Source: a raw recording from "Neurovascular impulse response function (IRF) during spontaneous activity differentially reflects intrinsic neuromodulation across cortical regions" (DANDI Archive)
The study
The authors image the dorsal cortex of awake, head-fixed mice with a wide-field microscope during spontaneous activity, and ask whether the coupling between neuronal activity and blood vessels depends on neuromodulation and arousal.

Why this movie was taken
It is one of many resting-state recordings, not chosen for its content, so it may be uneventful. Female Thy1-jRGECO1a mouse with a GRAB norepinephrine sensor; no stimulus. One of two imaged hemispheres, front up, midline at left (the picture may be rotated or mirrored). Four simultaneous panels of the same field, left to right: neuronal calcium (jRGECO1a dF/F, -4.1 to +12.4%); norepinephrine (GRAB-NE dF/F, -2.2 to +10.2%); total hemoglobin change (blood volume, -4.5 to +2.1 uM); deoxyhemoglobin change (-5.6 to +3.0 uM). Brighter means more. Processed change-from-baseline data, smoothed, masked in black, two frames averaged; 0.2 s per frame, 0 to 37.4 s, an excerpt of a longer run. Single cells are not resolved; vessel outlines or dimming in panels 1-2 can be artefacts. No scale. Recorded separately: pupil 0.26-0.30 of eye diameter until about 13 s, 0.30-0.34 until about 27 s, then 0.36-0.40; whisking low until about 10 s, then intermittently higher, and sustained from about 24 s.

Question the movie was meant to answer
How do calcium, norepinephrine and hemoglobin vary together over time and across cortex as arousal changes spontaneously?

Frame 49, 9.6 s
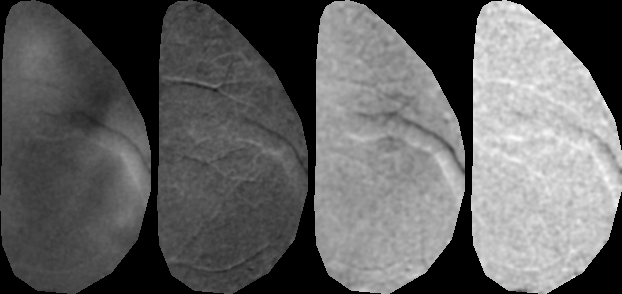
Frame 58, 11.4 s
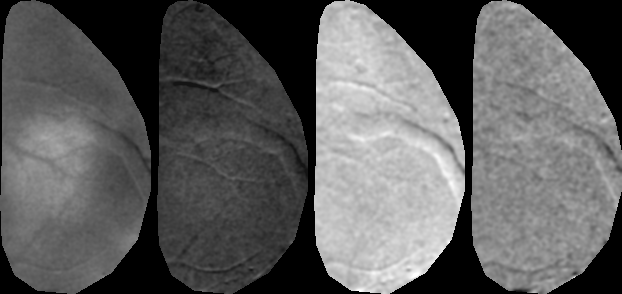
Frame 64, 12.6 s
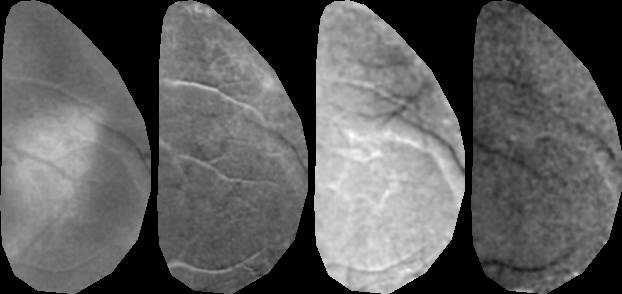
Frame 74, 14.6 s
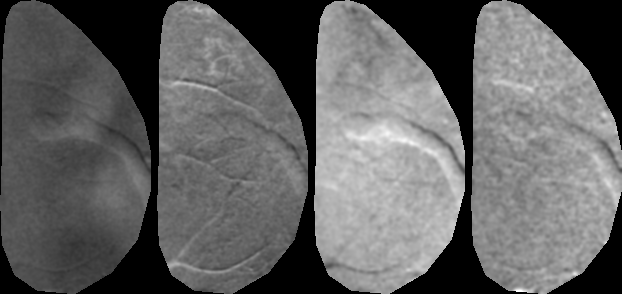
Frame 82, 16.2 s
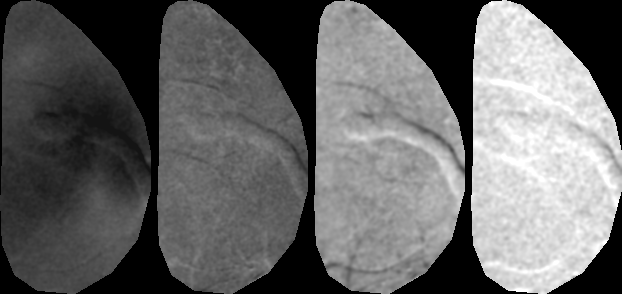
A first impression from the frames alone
One line appears to bound both bursts and silences, separating two alternating networks. Frames: medial-central bursts at 11.6-12.8, 20.4, 25.6, 30.8 and 36.2 s stop at nearly the same lateral line. At 18.0 s the pattern inverts: tissue medial to a similar line is quiet while the lateral strip is more active, and 9.6-10.6 s shows a similar split farther forward. The border therefore exists at low arousal and limits silence as well as firing. Inference: it may divide two thalamocortical modules, perhaps limb/trunk and face/whisker cortex, that switch in opposition. The notes described it only as the edge of bursts.

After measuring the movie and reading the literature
A fixed area border, not two alternating networks
In awake mouse cortex, spontaneous activity often steps up or down along one fixed oblique line that recurred in all six movies from four mice and fits the known border between the limb/trunk and face/whisker maps; the two sides mostly rise and fall together and seldom take turns.

What cannot be tested comes first: there is no atlas, no sensory map and only one hemisphere, so the names of the areas and any thalamic cause are inferred.

The seen part is a line. In the main movie, bursts at 12.8, 25.6, 30.8 and 36.2 s end along one oblique line in all five of its segments; the burst at 20.4 s does so only in the rear two. Because bursts defined that line, I let the computer search for the line of lowest local correlation in half of the time blocks and scored it in the other half. It held in six of six movies from four mice, in the lowest 0-2.5% of about 6,000 candidate lines.

The edge also appears with reversed contrast. In the main movie 9 of 15 lateral-bright frames (7 events) have their step within 5 px of the line, where uniform placement expects 4. Three of five other movies agree clearly, one is weak, and one, from the same mouse, does not (1 of 16). At 18.0 s the match is close in the middle and rear and 6-8 px lateral in front; at 9.6-10.6 s only the front, or front and middle, match. Reversed edges are weaker than burst edges.

Blood signals do not explain the strong frames: the steps at 12.8 and 18.0 s survive removal of hemoglobin. They may explain part of the weak ones, since the step at 9.6 s shrinks by a third and that at 11.8 s nearly vanishes. Smoothing and two-frame averaging cannot place an edge. The baseline could add a false reversed step, but the line is also seen in frame-to-frame differences.

The idea of two networks switching in opposition came out against. Of 14 reversed events, 3 show lateral rise with medial fall, 7 a lateral rise without medial fall, and 4 mainly a medial fall. The quiet patch at 18 s belongs to the second kind. Large opposite changes between frames are rare in all six movies, and raw correlation across the line is 0.74-0.94. Negative correlations after global regression occur but are biased by that step.

The low-arousal claim holds for the forward segment; the middle one does not stand out. My own lead, that the rear sharpens with arousal, failed in the main movie and is mixed elsewhere.

The simplest reading is the border between limb/trunk and face/whisker somatosensory cortex. The nearest paper I opened, PMC10592480, already separates whisker, forepaw, mouth and hindpaw areas from resting activity in this mouse line. What is left is a frame-by-frame overlay of both edge signs, which such a parcellation implies. The source paper was not available; its abstract does not mention it.

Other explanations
1. Surface vessel, window or hemodynamic feature. For: HbT steps near the line at frames 49, 90 and 155; regression shrinks or removes the step at frames 49, 58 and 60. Against: the main vessel crosses the line; frames 65, 90, 91, 129 and 182 survive regression; same line in four mice. About 5% for the line; a contribution to weak frames is likely. HbT regression can also remove true activity that drives HbT.
2. Baseline effect (medial bursts raise the run mean, leaving a false inverse step in quiet frames). For: values are change from baseline. Against: the line shows in frame-to-frame differences and the lateral strip truly rises in 7 of 14 inverse events. About 5%.
3. Two networks switching in opposition. For: GSR r reaches -0.81 for medial-centre against lateral-front at 11-24 s; 3 of 14 inverse events are opposite. Against: raw r for that pair is 0.35 in the same epoch; rare opposite changes in 6 of 6 movies; global regression biases r downwards. About 5%.
4. Active suppression across the border. For: the 3 opposite and 4 medial-fall events. Against: 7 events without a medial fall. Untestable here; about 10% as a contributor.

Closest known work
Nearest: PMC10592480 (opened, passages). Same Thy1-jRGECO1a line, awake wide-field imaging; k-means parcellation of spontaneous activity clearly delineates whisker, forepaw, mouth and hindpaw regions, best in quiet rest. Same: area borders set by spontaneous activity alone. Differs, and all that is left as new: overlay of medial-bright and lateral-bright edges frame by frame.
PMC10174627 (opened, passages): ICA domain maps with regional borders consistent across animals; with movement, correlation rises in somatosensory core, visual and retrosplenial domains and falls in barrel and auditory domains. Differs: no edge-polarity test in the passages read.
PMC11209646 (opened, passages): voltage imaging; arousal and movement coupling strongest in medial upper/lower-limb somatosensory cortex. Differs: no border measurement in the passages read.
PMC5328594 (opened, passages): spontaneous motifs and spike-triggered maps; area boundaries expected to be fixed by projections. Differs: no edge polarity.
PMC8514445 (search result only, not opened): atlas and functional alignment of wide-field maps.

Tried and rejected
- Maximum-gradient edge per row: jumped to vessels in weak frames; replaced by sigmoid fits.
- Ridge line sought in windows I chose by eye: this partly forced the agreement in position, so it was replaced by an automatic search with held-out blocks.
- Alternation of two networks: came out against.
- Rear segment sharpening with arousal: came out against in the main movie, mixed elsewhere.
- 'More than two territories': weak. Front and rear steps have opposite signs (both >1%) in 3 frames, 84-86, one event; at >0.5% in 19 frames, against 79 with the same sign.
- Fixed-threshold count of full-length inverse steps over 8 px: only about 1% of frames on the ridge in the main movie, rec_16124016, rec_16124035 and rec_16124003, so inverse edges are mostly weak.
- Display and excerpt: panels are two-frame averages with 1 px smoothing, which blurs an edge by about 1 px and cannot place one; pupil-selected 37 s excerpts favour arousal changes and make event rates unrepresentative.

